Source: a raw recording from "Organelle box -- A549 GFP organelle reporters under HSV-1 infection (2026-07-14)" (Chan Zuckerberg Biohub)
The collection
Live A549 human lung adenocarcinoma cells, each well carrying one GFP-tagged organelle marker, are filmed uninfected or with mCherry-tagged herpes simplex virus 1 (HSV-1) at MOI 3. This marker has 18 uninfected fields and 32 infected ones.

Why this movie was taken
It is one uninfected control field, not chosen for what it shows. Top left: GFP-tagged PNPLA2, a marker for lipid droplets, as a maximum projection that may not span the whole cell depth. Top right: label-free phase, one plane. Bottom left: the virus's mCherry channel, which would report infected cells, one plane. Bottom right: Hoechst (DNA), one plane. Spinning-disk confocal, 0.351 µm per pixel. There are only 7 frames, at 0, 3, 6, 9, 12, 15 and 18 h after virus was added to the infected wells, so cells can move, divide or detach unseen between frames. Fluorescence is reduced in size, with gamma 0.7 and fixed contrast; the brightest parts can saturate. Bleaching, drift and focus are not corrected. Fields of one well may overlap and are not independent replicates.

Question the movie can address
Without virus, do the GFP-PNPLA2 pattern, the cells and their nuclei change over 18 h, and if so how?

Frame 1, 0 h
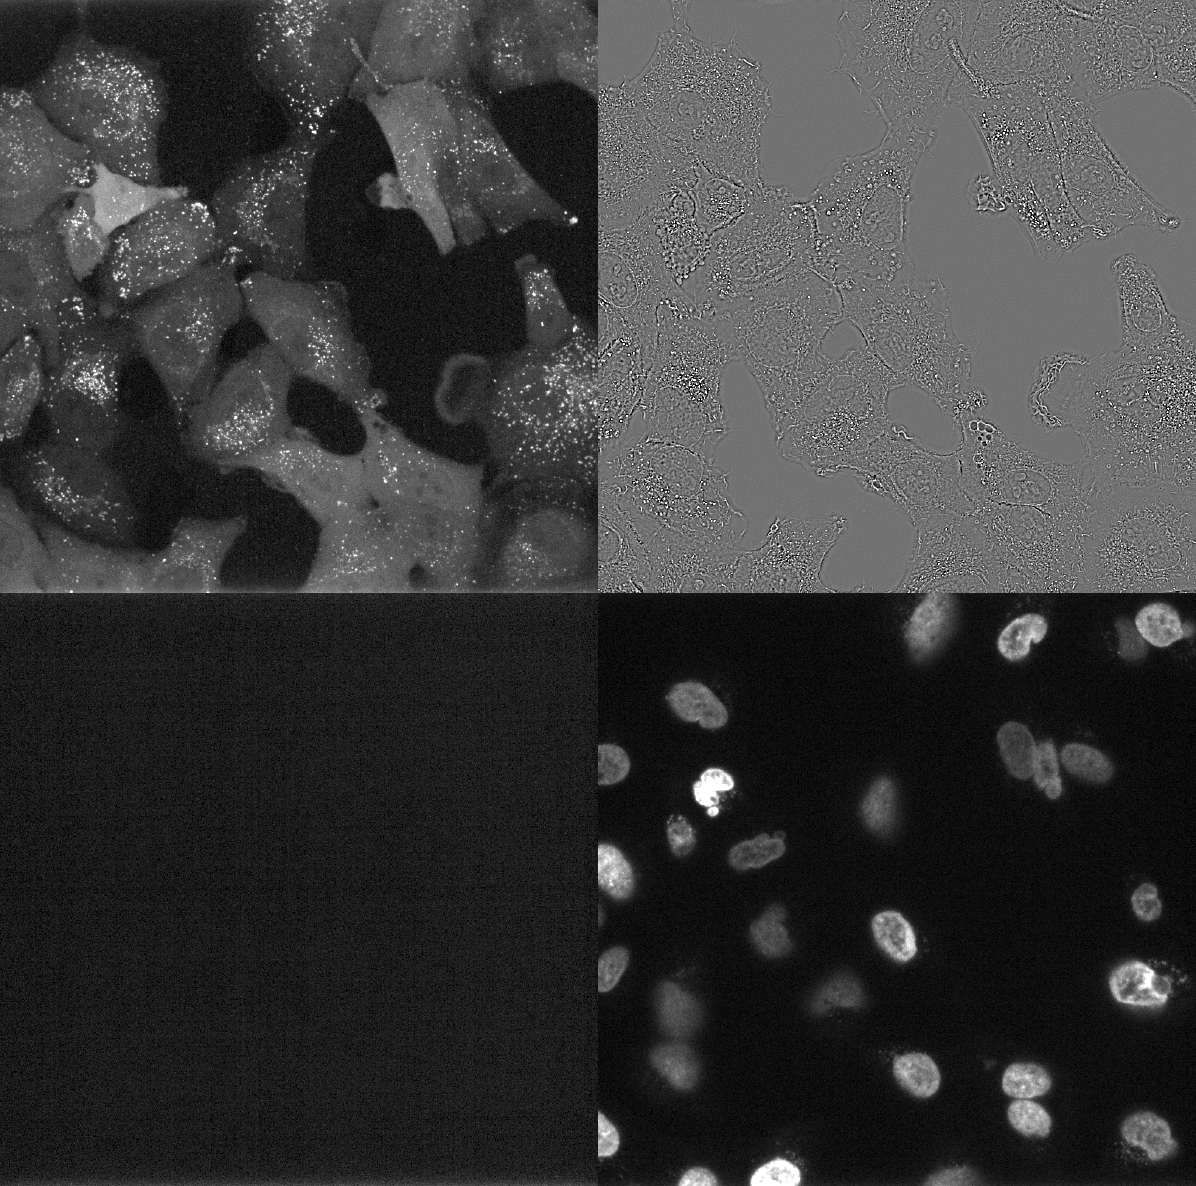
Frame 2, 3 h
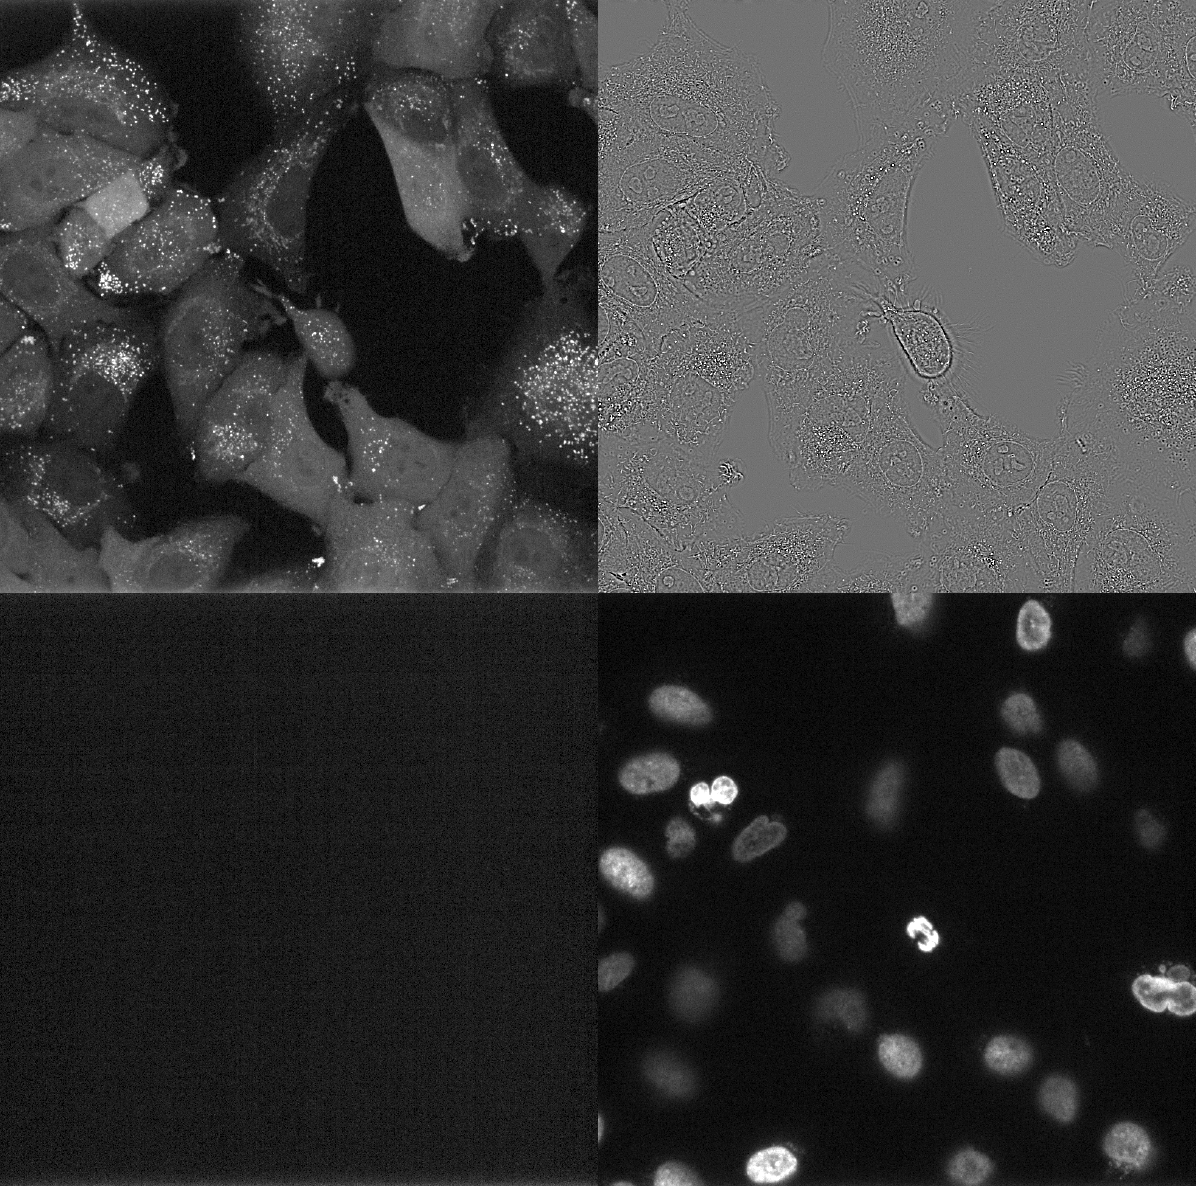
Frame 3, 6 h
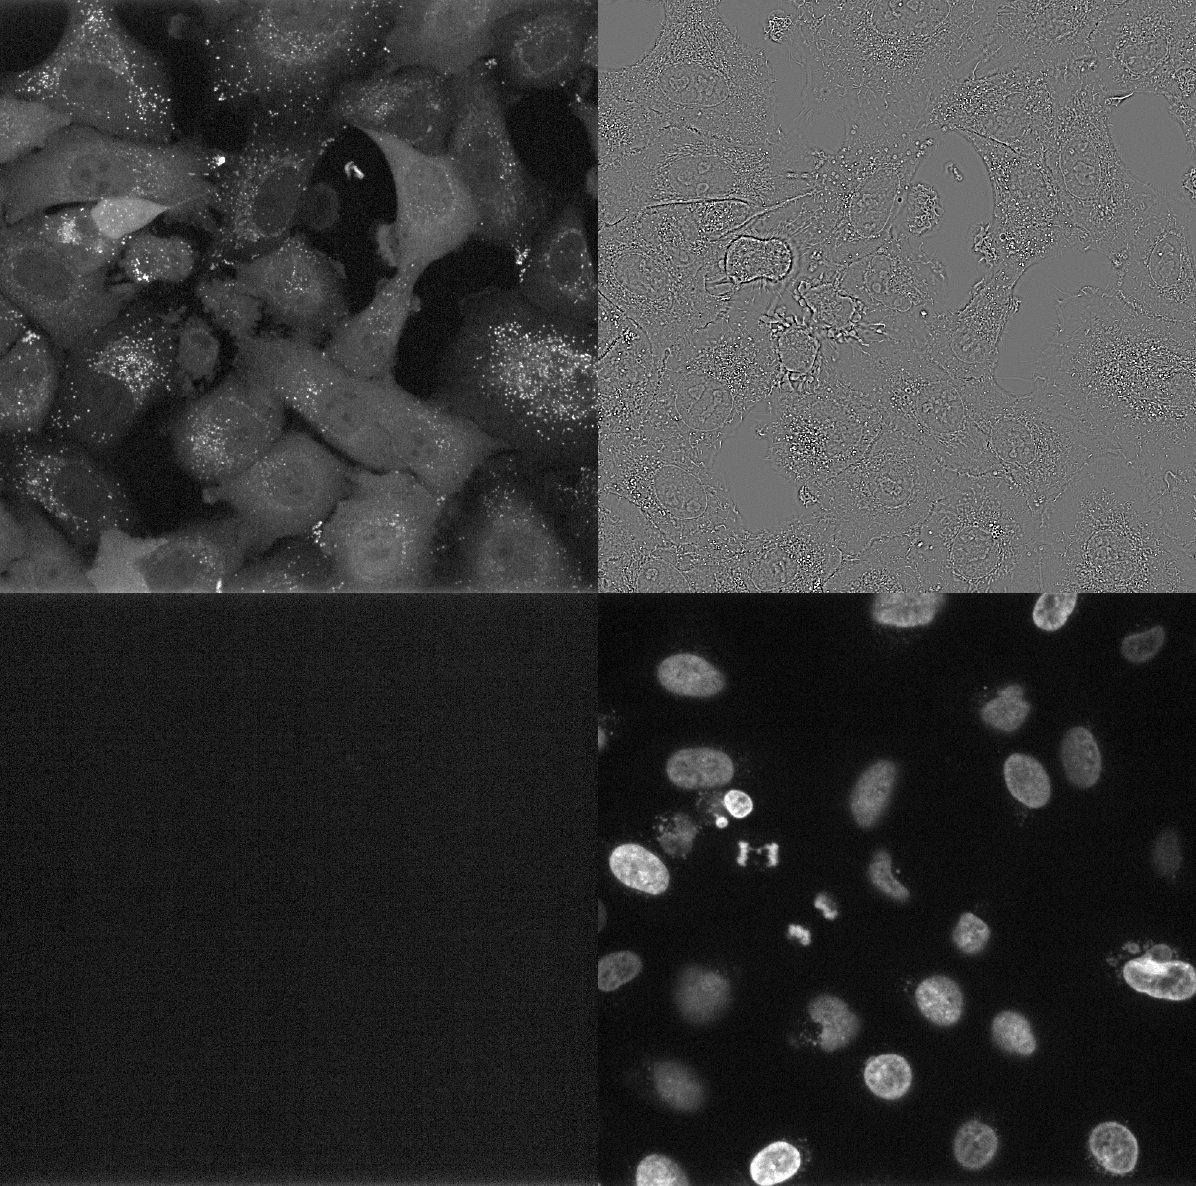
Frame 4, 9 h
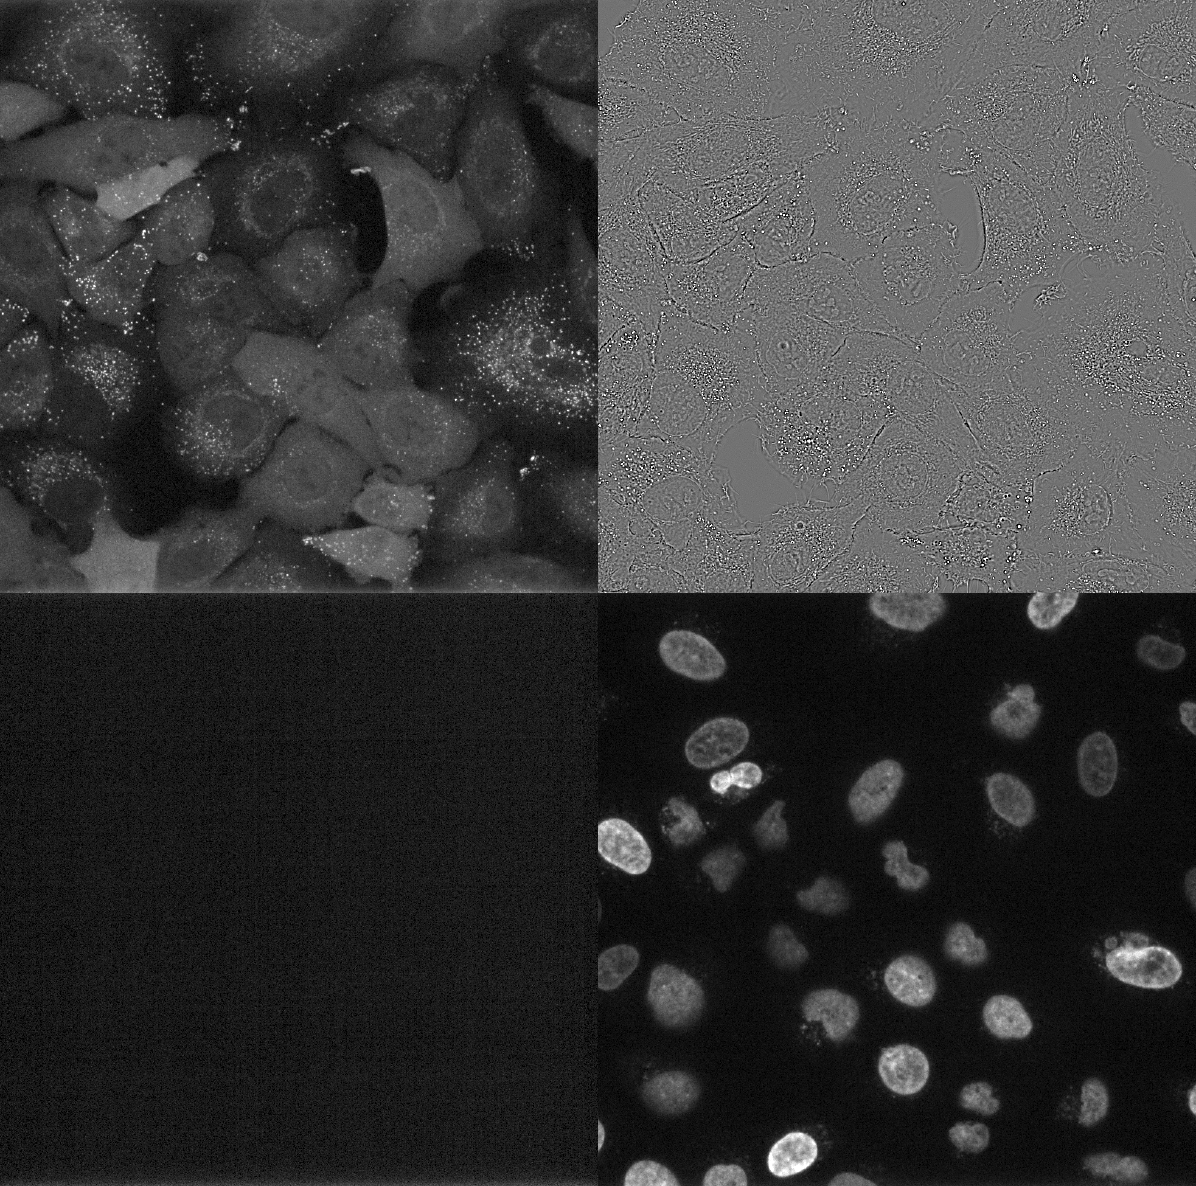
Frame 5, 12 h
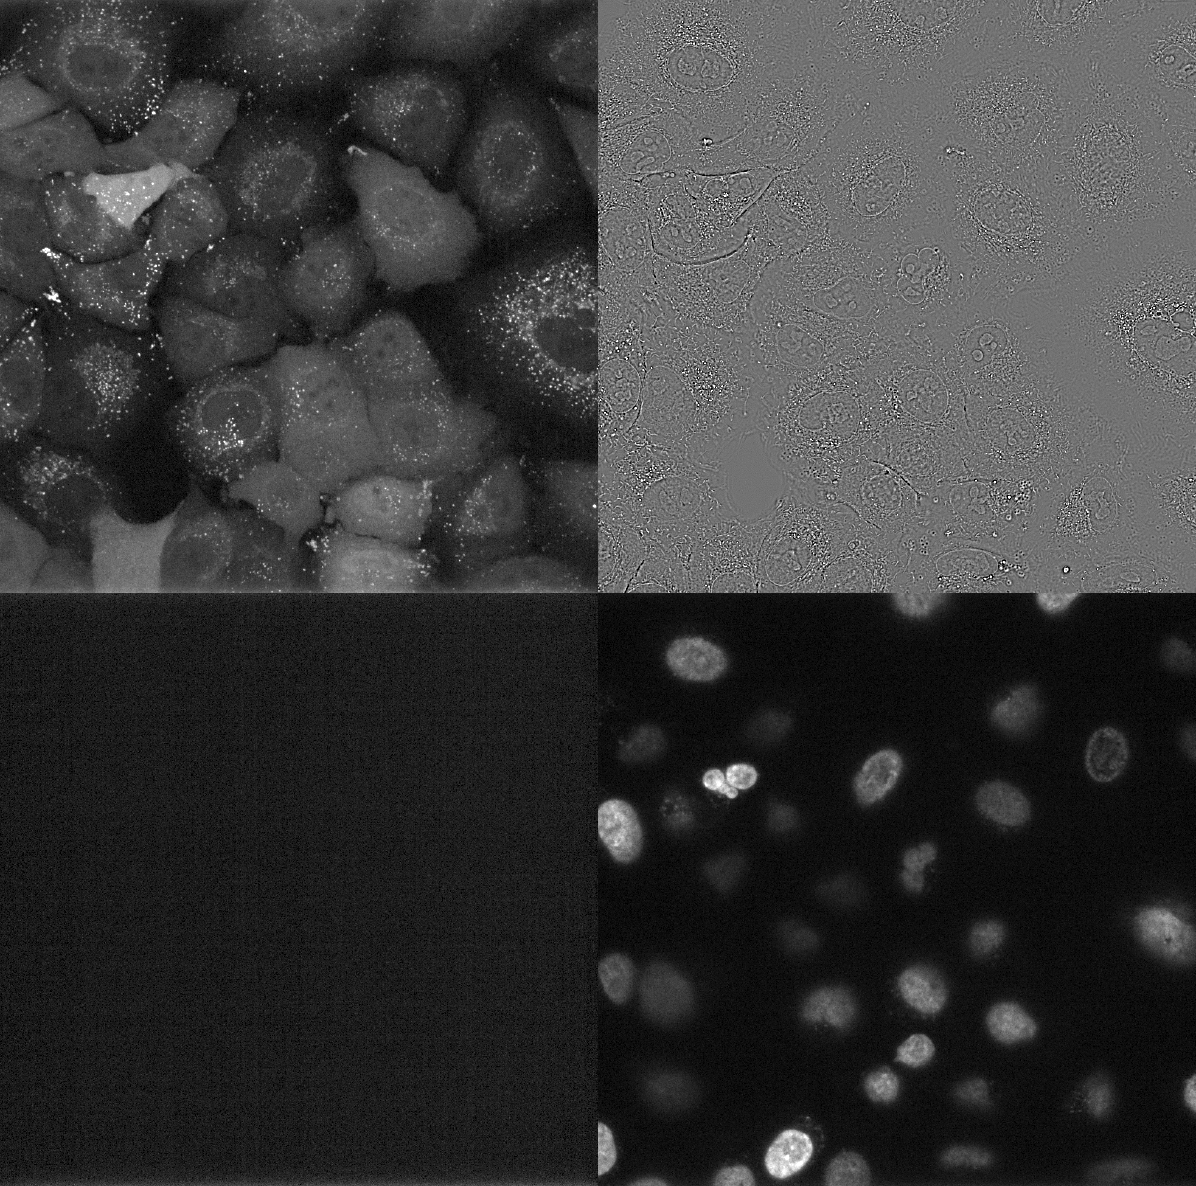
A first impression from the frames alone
PNPLA2 puncta fade across the uninfected sheet while the diffuse lipase pool persists. Frames: puncta-rich cells are common at 0 h, but by 18 h most cells are mainly diffuse. Per the earlier notes, bright puncta fall from about 980 to 400 and the punctate share from about 13% to 8%, while total GFP drops only about 7%. Division dilutes puncta per cell but should not lower the field total. Open substrate closes over the same period. Inference: stored lipid may be consumed, or lipase may leave droplets, as medium nutrients fall, cells crowd, or the culture recovers from plating or dye. Any viral effect on droplets must be measured against this baseline.

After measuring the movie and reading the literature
Lipase spots dim in uninfected lung cells
Over 18 hours without virus, bright spots of a tagged fat-splitting enzyme became fewer and dimmer in four filmed fields of cultured lung cells, partly because whole cells dimmed, and the film cannot show whether stored fat was used up.

The lipase PNPLA2 sits partly on lipid droplets and partly in the cytosol. What caused the change below is untested: there is no lipid dye, full stack or bleaching control.

Seen: in this uninfected A549 field bright GFP-PNPLA2 puncta drop from 870 to 300 in 18 h and their share of cell GFP from 6.9% to 3.1%, while the field mean falls 6%. The first reader's observation holds in direction and roughly in size. The "persisting" diffuse pool holds only for the whole field: nuclei rise from about 24 to 37, and GFP per covered area falls 23%. Two cells followed throughout lose 25-28% of GFP over the nucleus while their bright puncta fall from 48 to 18 and 26 to 12. They were chosen because they were bright at the start, so they illustrate rather than estimate.

Could display or projection produce it? Partly. Dimming frame 1 to the final diffuse level and blurring it to the final spot width leaves 619 puncta, against 304 seen, so together these explain about 46%. The maximum projection may miss part of the cell, and puncta outside it would be lost from view; this cannot be excluded.

All four uninfected fields opened fall in raw count. Beyond the controls, number falls in three: main, A_5_7 (578 expected, 317 seen) and modestly A_5_4 (371, 290). It does not in B_5_4 (661, 674), from the same well as main; only its share falls slightly. There, some cells keep large bright puncta to the end. A local-contrast count also falls little in main (894 to 667) and rises in B_5_4. The effect is therefore field-dependent.

Cause: refractile granules do not decline in the other uninfected fields, but fall in the two followed cells, and they are not droplet-specific. Soluble lipase does not rise as puncta fade. Lipolysis, release, lower expression and recovery from handling remain open; the early fall in three fields weakly favours handling.

Both infected fields opened also lose puncta (429 to 74; 669 to 202), so viral effects should be judged per cell against this drifting control.

The record reports no such measurement and no paper was found. The nearest paper opened, PMC11721518, shows state-dependent GFP-ATGL on droplets under starvation. What remains is an unexplained baseline drift in untreated A549: a useful caution, not a discovery.

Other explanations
1. General dimming (bleaching, thinning, dilution, lower expression) against a fixed threshold. FOR: accounts for about 38% of the loss in main and the whole count loss in B_5_4 with slight blur. AGAINST: predicts share 6.2% in main, seen 3.0%. Bleaching in particular: infected C_5_0 median GFP stays 43.4 to 43.0 to 12 h (39.3 at 15 h) and D_5_6 44.7 to 42.7 (36.9 at 15 h), but rounding may mask bleaching. As sole cause in main: 0.15.
2. Focus or projection depth. FOR: later cell edges look softer by eye; the projection may not span the cells. AGAINST: matched lateral blur is not enough. Puncta outside the stack remain untested; 0.2 as main cause of the remainder.
3. Lipolysis shrinking droplets. FOR: PNPLA2 is the rate-limiting lipase (established). AGAINST: label-free bright granules rise in three other fields (1416 to 1928, 1457 to 1824, 1532 to 1897) and change little in main (1606 to 1504); these are single-plane, not droplet-specific, and rise with cell area. In cells A and B they fall 85 to 70 and 85 to 59, which goes the other way. 0.3.
4. Lipase leaving intact droplets. FOR: mean GFP at granules halves in main (11.3 to 5.8). AGAINST: diffuse GFP in cells A and B falls, not rises; decoy-corrected fraction of occupied granules barely moves (0.101 to 0.087); B_5_4 hardly changes (13.6 to 11.8). 0.15.
5. Division and migration alone. AGAINST: cells A and B; A seen in place throughout. 0.05.

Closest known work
Nearest, PMC11721518 (opened at passages): GFP-ATGL on oleate-loaded droplets in U2OS, fed or starved 4 h; its droplet localisation depends on DFCP1 when starved. Same: GFP-ATGL association with droplets varies with cell state. Differs: oleate, starvation, lipid dye, no long unperturbed series. Left as new: only the 18-h drift of PNPLA2 puncta in untreated A549, without a cause.
PMC9604479 (opened at passages): A549 hold droplets in normal medium and depleting them slows growth; fixed Oil Red O, no live course in the passages read.
PMC8280141 (opened at passages): virus-induced droplets rise early and return to baseline by 72 h, with mock controls; BODIPY, other cells.
PMC9262197 (opened at passages): HSV-1 transiently enlarges droplets, compared with uninfected cells by tomography.
PMC6989686 (abstract only): fasting drives ATGL onto droplets, opposite to a simple nutrient-loss reading.

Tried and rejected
Edge-width and steepness as a focus test: inconsistent as clear background vanishes. Hoechst single-plane sharpness does not test the GFP stack. Phase spot counts as a droplet assay: non-specific. A check failed on a shape error, redone in 28 and 32; a check returned nothing, rerun faster as 37. Four listed infected fields were not opened (limit of five).

